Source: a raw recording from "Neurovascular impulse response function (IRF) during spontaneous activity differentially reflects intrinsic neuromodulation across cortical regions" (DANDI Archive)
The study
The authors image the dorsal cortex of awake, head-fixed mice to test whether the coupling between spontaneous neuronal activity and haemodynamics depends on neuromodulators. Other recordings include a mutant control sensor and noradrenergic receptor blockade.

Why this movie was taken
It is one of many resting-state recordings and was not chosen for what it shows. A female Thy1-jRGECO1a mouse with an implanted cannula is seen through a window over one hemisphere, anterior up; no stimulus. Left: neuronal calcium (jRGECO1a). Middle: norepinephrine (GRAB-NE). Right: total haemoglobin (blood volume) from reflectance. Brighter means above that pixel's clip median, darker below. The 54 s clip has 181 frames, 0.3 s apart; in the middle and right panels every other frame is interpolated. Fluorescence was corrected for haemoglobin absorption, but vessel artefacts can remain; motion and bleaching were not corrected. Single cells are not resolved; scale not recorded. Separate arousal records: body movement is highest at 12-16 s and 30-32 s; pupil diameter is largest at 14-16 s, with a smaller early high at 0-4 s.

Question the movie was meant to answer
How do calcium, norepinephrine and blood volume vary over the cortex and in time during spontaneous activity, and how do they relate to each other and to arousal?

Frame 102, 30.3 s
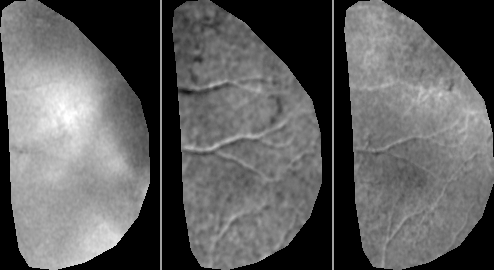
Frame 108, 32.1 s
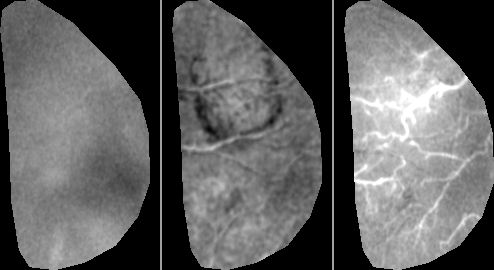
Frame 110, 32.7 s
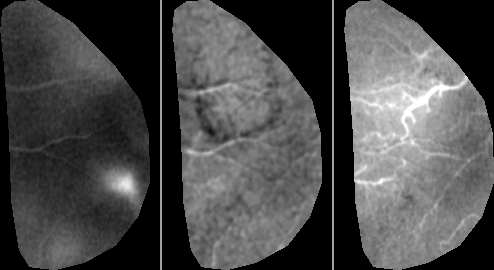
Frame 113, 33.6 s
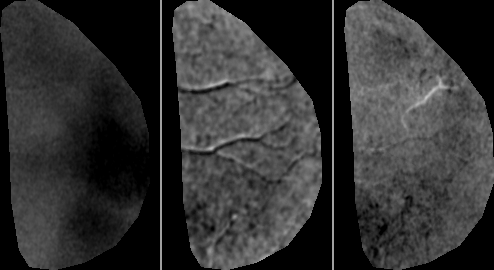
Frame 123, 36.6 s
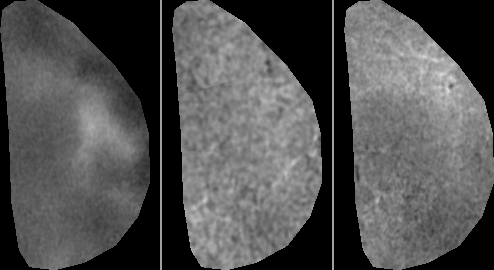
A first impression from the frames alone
A compact burst is followed by a deep, sharply bounded lateral silence while medial cortex stays active. Seen: the posterolateral territory dips at 32.4 s, fires intensely at 32.7 s, and by 33.6-33.9 s lateral cortex falls to the lowest calcium of the shown frames. At 33.9 s the quiet zone ends along an abrupt anterior-posterior border, with two medial patches active beside it. Known: local OFF periods can occur in awake cortex when arousal falls. Inference: the burst may trigger a local down-state through inhibition or withdrawn thalamic drive, with the sharp edge following an areal border. A regional silence just after movement is not explained by the background, and blood volume shows no matching lateral block.

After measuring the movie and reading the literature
Side of cortex briefly quiet, burst trigger unsupported
In one resting mouse, calcium in the outer part of the cortex fell unusually low for about half a second, once in 54 s; similar bursts were followed by such lows about as often as chance predicts (6 of 43), and its razor-sharp edge was made by the display range.

What cannot be claimed comes first. The cause of this event was not testable: there are no electrical recordings and no uncorrected fluorescence. The burst-trigger test that could be run came out against the idea.

What is seen is one episode in one 54 s clip of one mouse. A compact posterolateral spot fired at frame 110 (32.7 s). Lateral calcium then went +2.2, -1.8, -4.2, -4.8% over frames 111-114, and was back at -2.4% in frame 115. An independent lateral strip has the same two lowest frames. Blood volume and norepinephrine sensor show no matching regional difference, so a neuronal source is likely, though not proven.

Its most striking features do not hold. At frame 114, 78% of the dark region lies on the display floor, and the visible edge above it is a ramp about a quarter of a hemisphere wide. Slope and depth below the floor are unknown. Medial cortex was also low at frame 113, and the whole-cortex mean is at its lowest then. Only one medial patch was clearly raised at frame 114.

The trigger claim was counted. At the same site, 0 of 8 other bursts were followed by a lateral fall. With a looser definition in three clips of this mouse, 6 of 43 bursts were followed by a lateral low, against about 4.7 expected by chance. Lateral cortex was even above median between burst and silence. In the blockade clip a similar order, burst, lateral activation, low, appears once, although lateral cortex was already low during that burst. A rare effect remains possible.

Movement does not explain it well either: the 7 other bout ends in these clips gave no comparable fall.

My reading (about 65%) is a deep example of the short regional troughs of quiet-wake cortex. Low blocks of similar area occur in 3 of 4 other calcium movies, one with a similar outline in the same mouse. Against me, this event is larger than those once each pixel's variability is taken into account (28% of cortex beyond 2.5 robust SD, against 5-26%).

Quiet-wake up/down transitions and their inhibitory control (PMC5444901) and local OFF periods from thalamic inhibition (PMC4686423) are known. The record does not discuss this; the source paper was not found. What remains new is only a single mesoscale picture, at 3.3 Hz and relative to the clip median.

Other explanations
1. The burst triggers a lateral down-state through inhibition or lost thalamic drive (about 10%). FOR: order in time, 1 event; both separate low episodes of the main clip (f83; f113-116) came within 1.8 s of a compact burst, though bursts are so frequent (17) that this says little; in 826 a compact burst at f87-90 precedes the low at f94, with strong lateral activation at f90-92 between, as f111 lies between in the main clip. But 826 lateral cortex was already low (-3.8%) at f88, during the burst. AGAINST: average of 8 other bursts shows lateral calcium flat (-0.22, +0.06, +0.47, -0.50, -0.13 over five frames, SEM 0.2-0.5) with later minima +0.5 to -1.7%, within the random range (5th percentile -2.01). The same test does pick out the index event (-4.8%), so it can detect one. Pooled, 6 of 43 against about 4.7 by chance. The burst at f59, 1.4 s after the other movement bout, had no silence: the matched state was tested only once.
2. Undershoot after movement (about 12%). FOR: silence 1.6-1.9 s after the 30-32 s movement bin. AGAINST: in three same-mouse clips the other 7 bout ends did not give a comparable lateral fall; lateral minima in the next 2.7 s lay at percentiles 12-98 of random windows, index event at 5.
3. Haemodynamic correction or motion artefact (about 8%). FOR: HbT falls fast at 32-34 s and vessel outlines flicker; raw jRGECO1a not available. AGAINST: no regional HbT or GRAB counterpart; smooth shape; recovery in 0.3-0.6 s.
4. Areal border made visible (within the above; untested): no atlas registration. The remaining 5% is for causes not considered.

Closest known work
Nearest opened: PMC5444901 (passages). Awake head-restrained mice in quiet wakefulness show frequent up/down transitions, and driving PV or SST cells moves cells to the down state up to about 2 mm away. Same: awake quiet down-states and the inhibitory route. Differs: patch/LFP and optogenetics, no mesoscale map, no natural focal burst as trigger. Left as new: one mesoscale picture of a sub-second lateral low beside a brighter medial patch, which is descriptive only.
PMC4686423 (opened, passages): weak thalamic reticular activation in awake mice induces slow waves with OFF periods (mean 122 ms) in a local cortical region. Same: locality and the thalamic route. Differs: induced, shorter, electrophysiology.
PMC5648115 (opened, passages): widefield Thy1-GCaMP6 with haemoglobin correction, awake and anaesthetised; haemodynamics lag calcium by 0.6-1.5 s, like the lag here. Differs: averaged connectivity, no single regional silences.
PMC9722264 (opened, passages): slow waves with silent periods and refractoriness, mostly under anaesthesia; states that such activity can be local and occur in awake rest.
PMC5328594 (not opened, abstract): spontaneous mesoscale motifs. PMC12632314 (not opened, abstract): locally induced ON/OFF periods in awake mice.

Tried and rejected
Sharp border: not supported; floor clipped and visible ramp gradual. Burst as sufficient trigger: 0 of 8 strict, 6 of 43 loose against about 4.7 by chance. My own first reading that a post-movement undershoot deepened the event: weakened, because the other 7 bout ends gave no comparable fall; now only a rival. Simultaneous HbT or GRAB block: none. Medial activity throughout: rejected, low at f113. Unique in dF/F: rejected; unusual in robust SD: kept as evidence against 'ordinary'.
Could processing make it? The display floor did make the hard edge. Subtracting the clip median makes 'low' relative to 54 s only. Calcium is every third 10 Hz frame, so events under 0.3 s and the true order of burst and dip can be missed. Smoothing of 0.8-1.5 px cannot make a 40 px ramp. The haemoglobin correction was not testable. One script stopped on an array-size error and its remainder was redone. Registration of the same-mouse clips was weak (r=0.24 and 0.09), so cross-clip region tests are approximate.

